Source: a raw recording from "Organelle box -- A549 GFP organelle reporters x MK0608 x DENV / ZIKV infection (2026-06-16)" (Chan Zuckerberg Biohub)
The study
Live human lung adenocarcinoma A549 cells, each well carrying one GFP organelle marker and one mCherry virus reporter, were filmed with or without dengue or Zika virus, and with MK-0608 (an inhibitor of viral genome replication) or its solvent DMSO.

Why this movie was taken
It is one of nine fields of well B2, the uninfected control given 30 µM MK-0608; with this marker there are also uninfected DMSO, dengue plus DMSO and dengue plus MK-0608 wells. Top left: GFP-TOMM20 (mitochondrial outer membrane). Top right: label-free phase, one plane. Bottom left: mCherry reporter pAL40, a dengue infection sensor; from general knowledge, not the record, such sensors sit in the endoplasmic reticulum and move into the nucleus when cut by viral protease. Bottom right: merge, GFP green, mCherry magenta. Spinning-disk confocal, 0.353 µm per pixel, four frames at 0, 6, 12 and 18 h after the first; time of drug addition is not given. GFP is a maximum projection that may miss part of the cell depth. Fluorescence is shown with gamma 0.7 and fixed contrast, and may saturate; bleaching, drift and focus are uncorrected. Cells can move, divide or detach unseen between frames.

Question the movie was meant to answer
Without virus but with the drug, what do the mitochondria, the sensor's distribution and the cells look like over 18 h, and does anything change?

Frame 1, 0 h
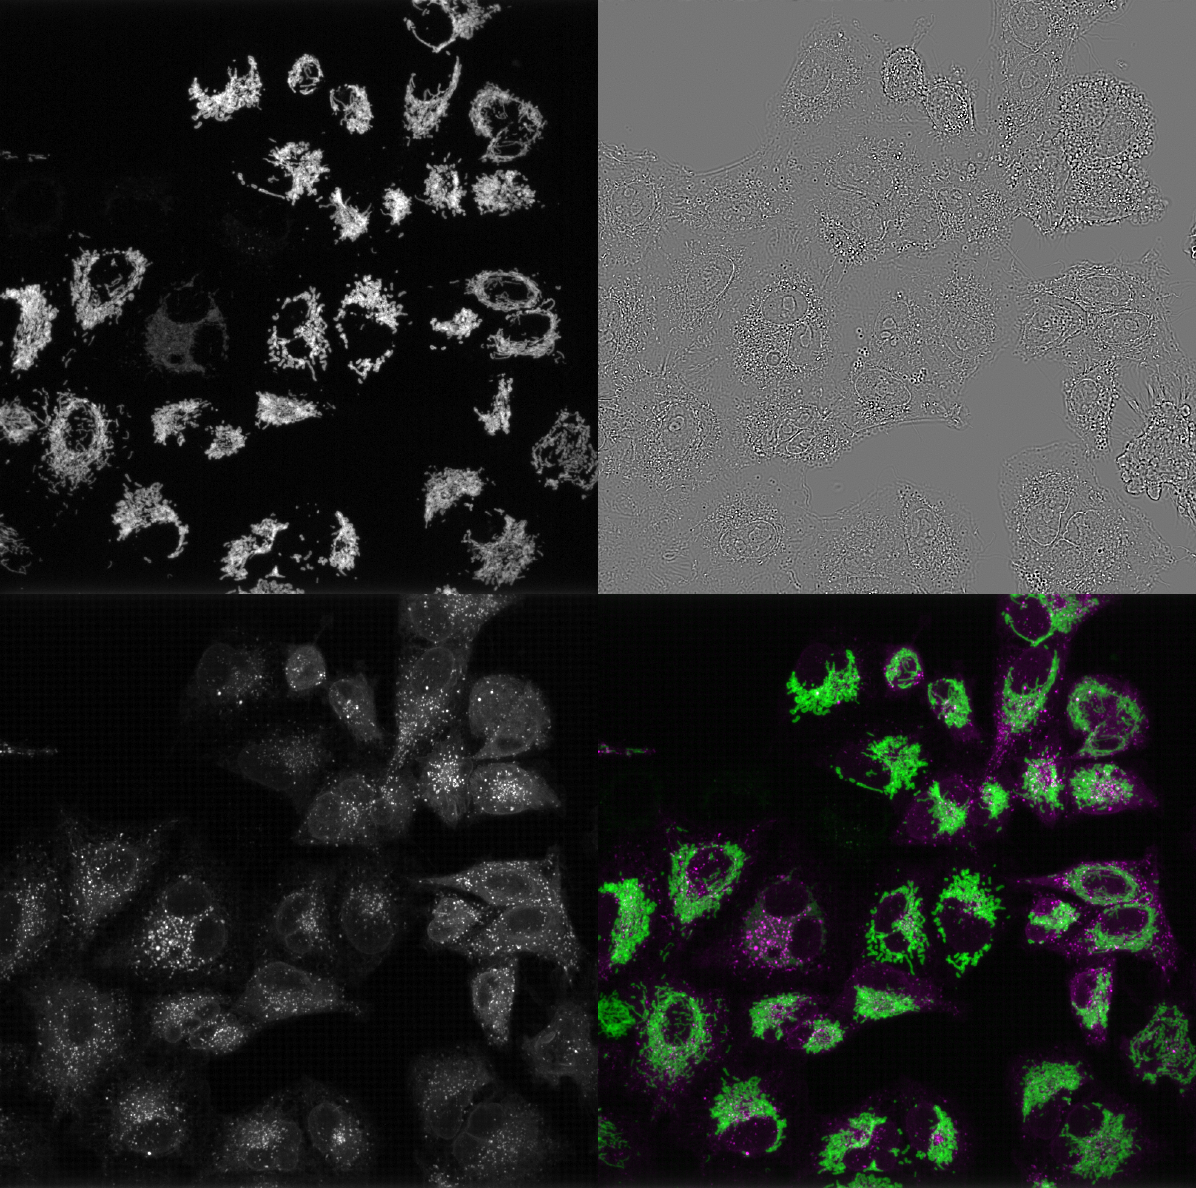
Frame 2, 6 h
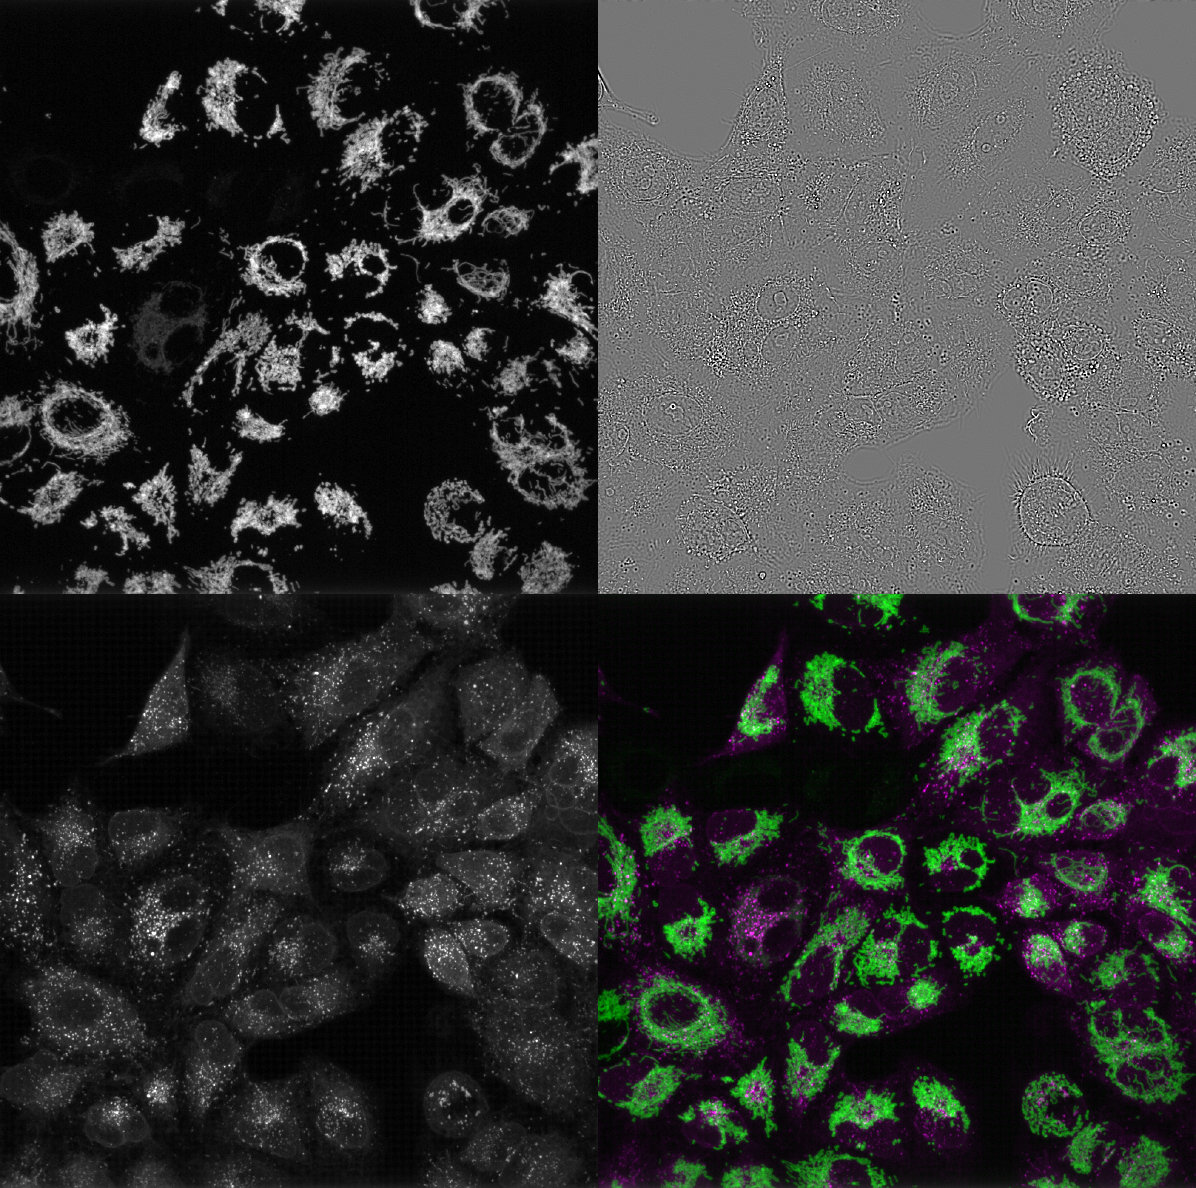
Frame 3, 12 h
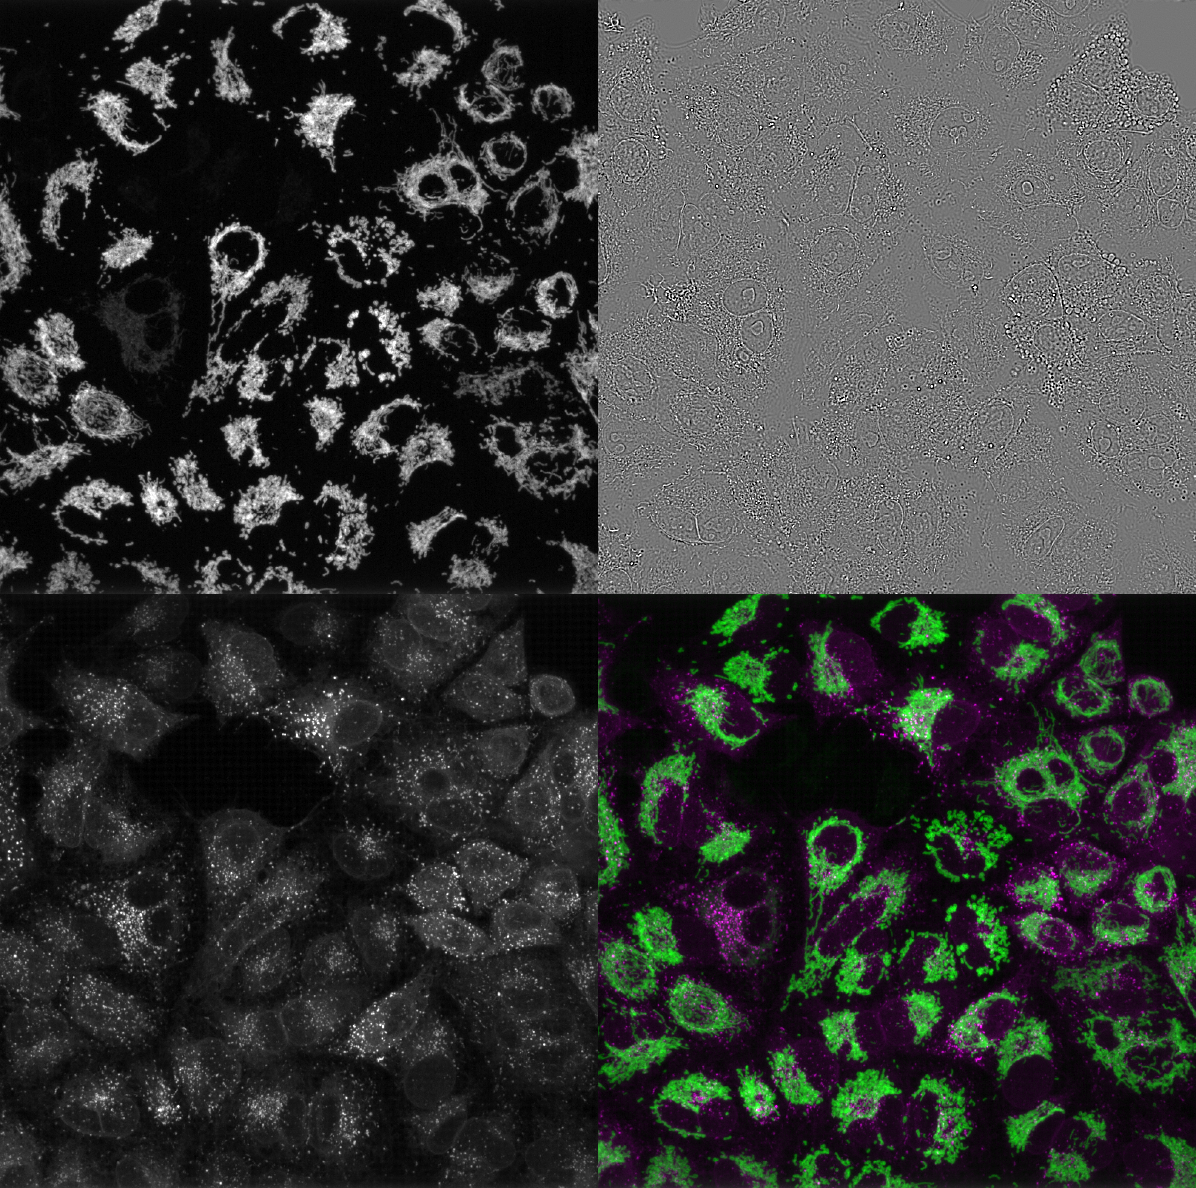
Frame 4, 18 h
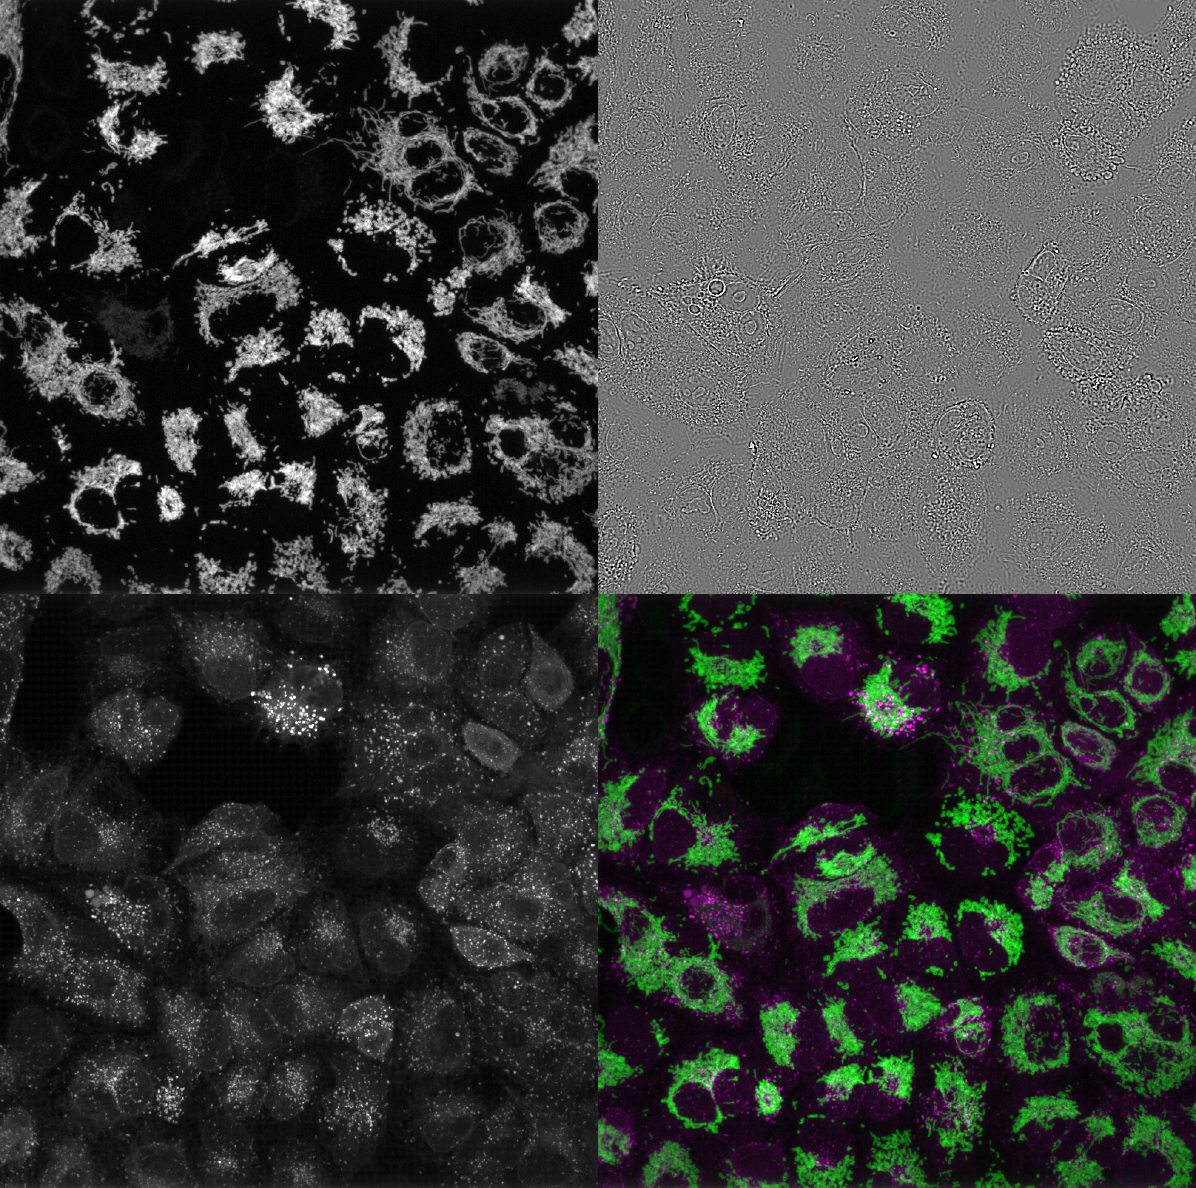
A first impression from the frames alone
Two adjacent cells show rounded or clumped mitochondria while nearby cells keep rods. Seen: a pair of compact mitochondrial rings at 6 h is followed at 12 h by scattered round units in the upper cell and thick blobs in the lower one. At 18 h the probable upper cell still has round units, while its lower neighbour has a denser bed of short rods. Known: fission, depolarisation, calcium overload or overexpression of an outer-membrane protein can round or clump mitochondria. Inference: if these are sisters of one division, a shared inherited state could explain why only this pair is affected, and why one recovers first.

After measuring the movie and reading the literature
Lumpy mitochondria in some lung cancer cells
Two neighbouring uninfected lung cancer cells have short, thick or rounded mitochondria, but similar-looking cells occur with and without the drug, and enlarged mitochondria are already described for this cell line.

Tests that came out weak or cannot be run come first. Sister origin and membrane state cannot be tested at 6 h spacing without a dye. Whether the drug changes the frequency of coarse cells is not settled: blind scoring found 8 of 36 crops with drug and 4 of 36 without (p=0.34), while the width measure leaned the other way (23/235 vs 20/149 clusters above the top decile, p=0.32; medians 0.29 vs 0.33, p=0.03). With one well per condition and repeated cells, neither counts as an effect.

What is seen: right of centre, two adjacent uninfected A549 cells carry short, thick or rounded mitochondria while nearby cells keep long thin tubules in the same frames. Wide units make up 9/18, 16/41 and 16/39 in the upper cell and 10/17, 10/24 and 6/18 in the lower at 6, 12 and 18 h, against a median share of 0.31; the 12 and 18 h intervals include that median. The measure agrees only moderately with blind scoring (AUC 0.79), so after 6 h the case rests on the images.

The story attached to the cells does not hold. Two coarse neighbours are already present at 0 h; the '6 h rings' lie around large nuclei; the lower cell at 18 h still looks short and thick, so recovery is not shown. A third neighbour looks granular by eye but not by width.

Similar cells appear by eye in five of five other movies, including two of two solvent controls, so MK-0608 is not required. Marker brightness does not predict the wide share, but does weakly predict the upper width (0.16); overexpression is not excluded.

The nearest paper opened, PMC7993880, reports enlarged, near-spherical mitochondria in untreated A549 cells, stable over 4 h. That these cells show the same thing is inferred: the units are smaller and nucleoids were not imaged. What is left is one untracked resemblance, in B2_2, between a coarse cell at 0 h and two coarse cells from 6 h. In the main movie no division is needed, and neighbours are alike in only one of three measures.

Maximum projection could merge overlapping tubules or turn vertical ones into dots. Detached round units and sharp neighbours make that unlikely as the full cause, but the z-slices would be needed to exclude it.

Verdict: a visible but ordinary difference between cells, most likely already described for this line; the cause is untested.

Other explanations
1. Sisters sharing an inherited state (about 0.2 that the pair come from a recent division; compatible with the best explanation). For: adjacent, both low in diffuse mCherry (lowest 0-17% of their frames); 1 suggestive case in B2_2, one coarse cell at 0 h then two at 6-18 h. Against: two coarse neighbours already at 0 h, one with a lobed nucleus like the later upper cell; neighbour similarity appears in 1 of 3 measures (wide share 0.047 vs permuted -0.052, p=0.036; p90 width p=0.84; roundness p=0.30; repeated cells, uncorrected).
2. MK-0608 mitochondrial toxicity (about 0.1). For: 2'-C-methyladenosine impairs mitochondrial transcription (PMC3499576); blind counts lean that way. Against: coarse cells in DMSO; p=0.34; width leans the other way.
3. GFP-TOMM20 overexpression (about 0.1). Brightness does not predict wide share (r=-0.04; rank -0.02); against my reading, it weakly predicts p90 width (rank 0.16, p=0.0004). A background effect of the marker cannot be excluded, no unlabelled cells.
4. Stress, depolarisation or calcium (about 0.1): no dye; the cells stay attached and spread at the frames seen.
5. Projection, resolution or display (about 0.1): overlapping tubules can merge into thick blobs, vertical tubules project as dots, fixed gamma broadens bright edges, and sparse cells resolve better. Sharp neighbours and detached round units make it unlikely as the whole cause, but without z-slices it is not ruled out.

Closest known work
PMC7993880 (opened, passages), the nearest: A549 cells contain enlarged mitochondria with clustered mtDNA nucleoids. Same: A549 without virus or drug, near-spherical or swollen mitochondria by Tom20 and matrix GFP, marked heterogeneity, diameters stable over 4 h. Differs: emphasis on heterogeneity within a cell, larger bulbs, nucleoids and membrane potential imaged. Left as new: only whole-cell coarse appearance at 6 h spacing to 18 h and the untested mother-to-pair resemblance. PMC3499576 (opened, passages): 2'-C-methyladenosine impairs mitochondrial transcription, not shape in A549 in the passages read. PMC12706016 and PMC12322191 (abstracts only): unequal mitochondrial segregation, the opposite of a shared sister state. PMC8595210 (abstract only): mitochondria fragment in mitosis.

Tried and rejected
Hessian ridge scale and anisotropy: inconsistent ranking of targets, near the resolution limit. Round-object and fat-round measures: did not rank the targets consistently. Phase correlation on GFP and phase: implausible jumps, only mCherry shifts (10 px or less) used. Nearest-neighbour permutation: 1 of 3 measures. Pooled mCherry association (-0.18): carried mainly by the main field, repeated cells. Blind scoring: one scorer, random crops at 0 and 12 h only, condition labels hidden, but I had already seen the movies. My first wording, that coarse cells are 'as common' in DMSO, is withdrawn as untestable at these counts. No dengue + DMSO movie opened.

